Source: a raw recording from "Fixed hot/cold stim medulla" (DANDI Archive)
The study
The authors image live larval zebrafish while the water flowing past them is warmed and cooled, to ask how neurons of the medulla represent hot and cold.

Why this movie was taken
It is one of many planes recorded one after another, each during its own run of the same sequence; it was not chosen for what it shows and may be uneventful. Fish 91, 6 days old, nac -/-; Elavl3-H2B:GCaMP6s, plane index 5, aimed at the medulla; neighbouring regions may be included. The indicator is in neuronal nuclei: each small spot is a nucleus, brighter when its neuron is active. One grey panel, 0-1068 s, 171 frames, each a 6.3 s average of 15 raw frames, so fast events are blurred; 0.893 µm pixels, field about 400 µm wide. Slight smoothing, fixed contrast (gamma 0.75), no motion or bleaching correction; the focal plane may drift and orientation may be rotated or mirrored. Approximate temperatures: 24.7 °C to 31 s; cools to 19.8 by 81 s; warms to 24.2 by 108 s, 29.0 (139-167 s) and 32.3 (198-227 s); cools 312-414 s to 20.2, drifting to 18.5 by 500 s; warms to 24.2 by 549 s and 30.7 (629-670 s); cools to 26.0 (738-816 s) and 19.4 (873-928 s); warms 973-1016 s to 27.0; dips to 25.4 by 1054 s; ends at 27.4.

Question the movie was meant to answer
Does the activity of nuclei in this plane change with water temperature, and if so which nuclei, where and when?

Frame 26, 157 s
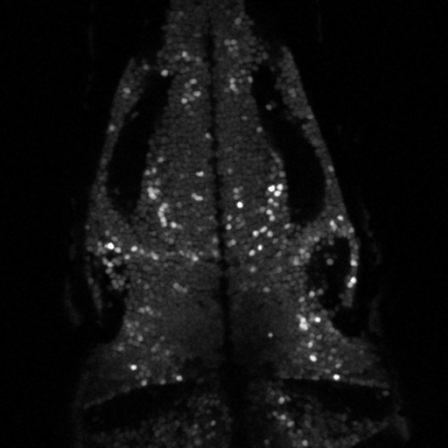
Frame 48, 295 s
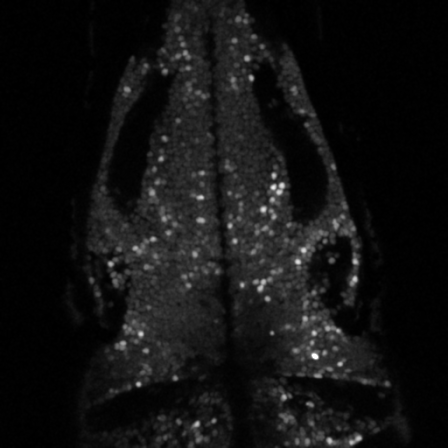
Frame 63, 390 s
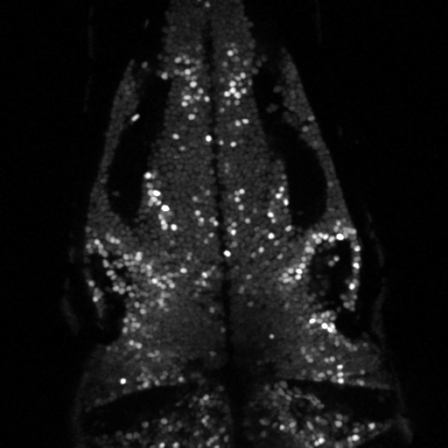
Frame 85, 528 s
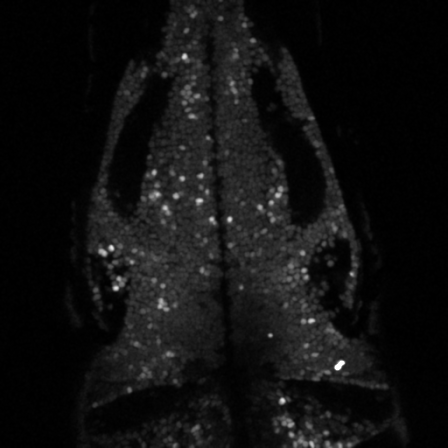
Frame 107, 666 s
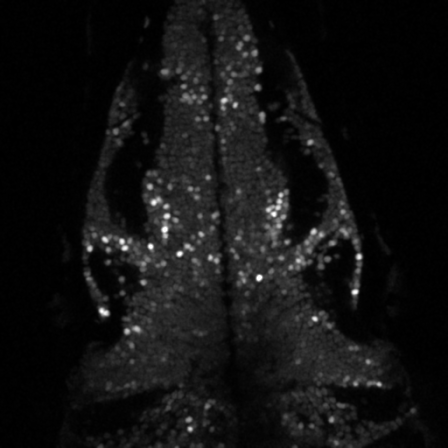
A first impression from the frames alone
The same small paramedian constellation is bright at two separate hot plateaus. Frames: four bright nuclei in the same arrangement appear at 239 s (about 32 °C) and 697 s (about 31 °C), when the neuropil and pocket outlines also look closely alike. At 666 s, in a similar plane and near 30 °C, the most rostral-lateral member is already bright while the others are weak. At 0 s (24.7 °C) and 88 s (cold), in roughly similar planes, this arrangement is not evident. Inference: this may be a small heat-activated ensemble that the notes missed because they compared only frames at other depths. It would qualify the conclusion that no heat candidate survives. The notes' description of scattered medial cells flaring near 710 s may include these cells. Activity after movement is the main rival explanation, since the fish moved before both times (about 220 s and 641-660 s).

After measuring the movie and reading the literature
Four hindbrain cells relight during both hot periods
In one fish larva, four hindbrain neurons near the midline lit up in both hot periods and were dim in the two cooler frames that best matched in depth, but the fish had probably moved before each hot period, so heat and movement cannot be told apart.

First, what could not be tested: there is no swim in cooler water at this depth, no hot period here without a probable swim before it, and no tail record. The cause is therefore open.

The observation itself holds. Four nuclei beside the midline recur in the same arrangement at 239 s and 697 s, with half a pixel between frames and centroids within about one pixel, apart from one search that caught a neighbour. All four are about 6-11 times local background in both frames, partly clipped.

Focus is the main danger, as the tissue drifts during the temperature cycle. I matched depth using inactive nuclei, with the four masked. Frames 1 (24.7 °C) and 16 (about 22 °C) match frames 113-114 at r = 0.79-0.82; adjacent hot frames reach 0.91-0.95 and off-depth frames 0.4-0.5. None of the four is bright in either control, nor with 2 px of misplacement allowed. Two frames carry this, and the match is imperfect.

The four belong to 13 of 52 active nuclei bright in both hot episodes and neither control, against 5 of 52 in the reverse class. The excess holds at five thresholds, from 12 v 6 to 6 v 1. In frames not used to choose the 13, 11-12 are bright when hot and none in three poorer-matched controls. But frame 1 has fewer active nuclei overall, and hot-control recurrence is also above chance, so this is not clean heat selectivity.

Several measurements go against simple heat tuning. At 671-678 s, near 30.8 °C and at a depth like frame 38, three cells are only 1.4-2.1; they rise at 684 s with temperature about flat. Smear alone should have dimmed the fourth cell too, and did not, though a depth shift could contribute. Blur suggests movement around 207-226 s and 640-678 s. Both episodes end as the plane is lost, so duration is unknown.

The cells were found in none of three other planes of this fish. Fish 90 has many hot-only medial nuclei without matched controls; fish 94, moderately matched, shows 4 hot-only against 7 control-only.

So these are four heat-associated candidates in one fish, with movement unresolved. They qualify the claim that no heat candidate survives depth matching, no more. Averaging and lack of motion correction could distort timing, not create the on/off contrast between sharp frames. The record reports no such cells; the source paper was not found. The nearest opened paper describes swim-locked medial hindbrain neurons without heat.

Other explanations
1. Direct temperature coding (about 0.2). For: both hot episodes; cell 4 is at least 4.3 in every frame from 213 to 251 s and at least 7.0 from 659 to 709 s. Against: cells 1-3 at 671-678 s are 1.4-2.1 near 30.8 °C, then 3.7-6.1 at 684 s with temperature about flat; depth then resembles frame 38 (r 0.87, 0.86), where they were 2.8-4.4.
2. Movement or post-movement activity without heat (about 0.25). For: blur at 207-226 s and on and off at 640-678 s, around both episodes. Against: cells 1-3 rise about 25 s after the strong blur at 659 s, although weaker blur continues to 678 s. Swims in cooler water (132-138 s, 999 s) fell at other depths, so no test is possible.
3. Small focus difference (about 0.1). For: the control match is below that of adjacent frames; both episodes end as the plane is lost; the late rise of cells 1-3 could be partly depth. Against: 0 of 4 cells bright in either best-matched control.
4. Smear from movement hiding cells 1-3 at 671-678 s: imposed vertical smear lowers them (frame 38 to 1.8-2.6 at 4 px) but also lowers cell 4 to 3.5-4.8, whereas it was 8.4-8.9. Smear alone does not explain it; smear plus a depth shift might.
5. Different cells in chance alignment (<0.03): positions and surrounding texture match.
6. A special ensemble of four: not supported; nine other nuclei behave alike, three on the other side of the midline.

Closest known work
Nearest opened: PMC6134141, passages read. Same: medial hindbrain neurons of larval zebrafish active around swimming. Different: visually driven swimming, no temperature stimulus, an engrailed1b glycinergic stripe; cell identity is unknown here. Left as new: only that these four nuclei are bright in two hot episodes.
PMC13121368, passages read: cites Palieri et al. 2024 for the preoptic area in temperature navigation; no heat stimulus seen in those passages.
PMC12393609, passages read: heat only as an imaging irritant; no temperature-tuned cells seen in those passages.
Not openable: PMC10849091 (Palieri et al. 2024); PMC6037567 and PMC6078815, ids guessed from memory. That heat-responsive hindbrain neurons exist in larval zebrafish is recalled knowledge, not tested here.

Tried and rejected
Tests needed that could not be run: a swim in cooler water at this depth; hot water without a preceding swim at this depth; tail movement; a z-stack; the same cells in another plane.
Also rejected: fish 90 as replication, because its texture match falls along with the heat-associated activity; frame 15 (88 s) as a main control; frame 49 (301 s, 31.9 °C) as a later hot sample, match 0.51, unusable for cells 2-4. Random-pixel base rate: 2.9% of pixels are hot-both and control-neither, which is a base rate and not a test of four hand-picked cells.
Processing: each frame averages 15 raw frames, so movement or depth change within 6.3 s is blurred; no motion correction was applied. Fixed contrast and gamma cannot create the on/off difference, but they clip the peaks. Averaging could alter timing within one frame and the dim values at 659-678 s.

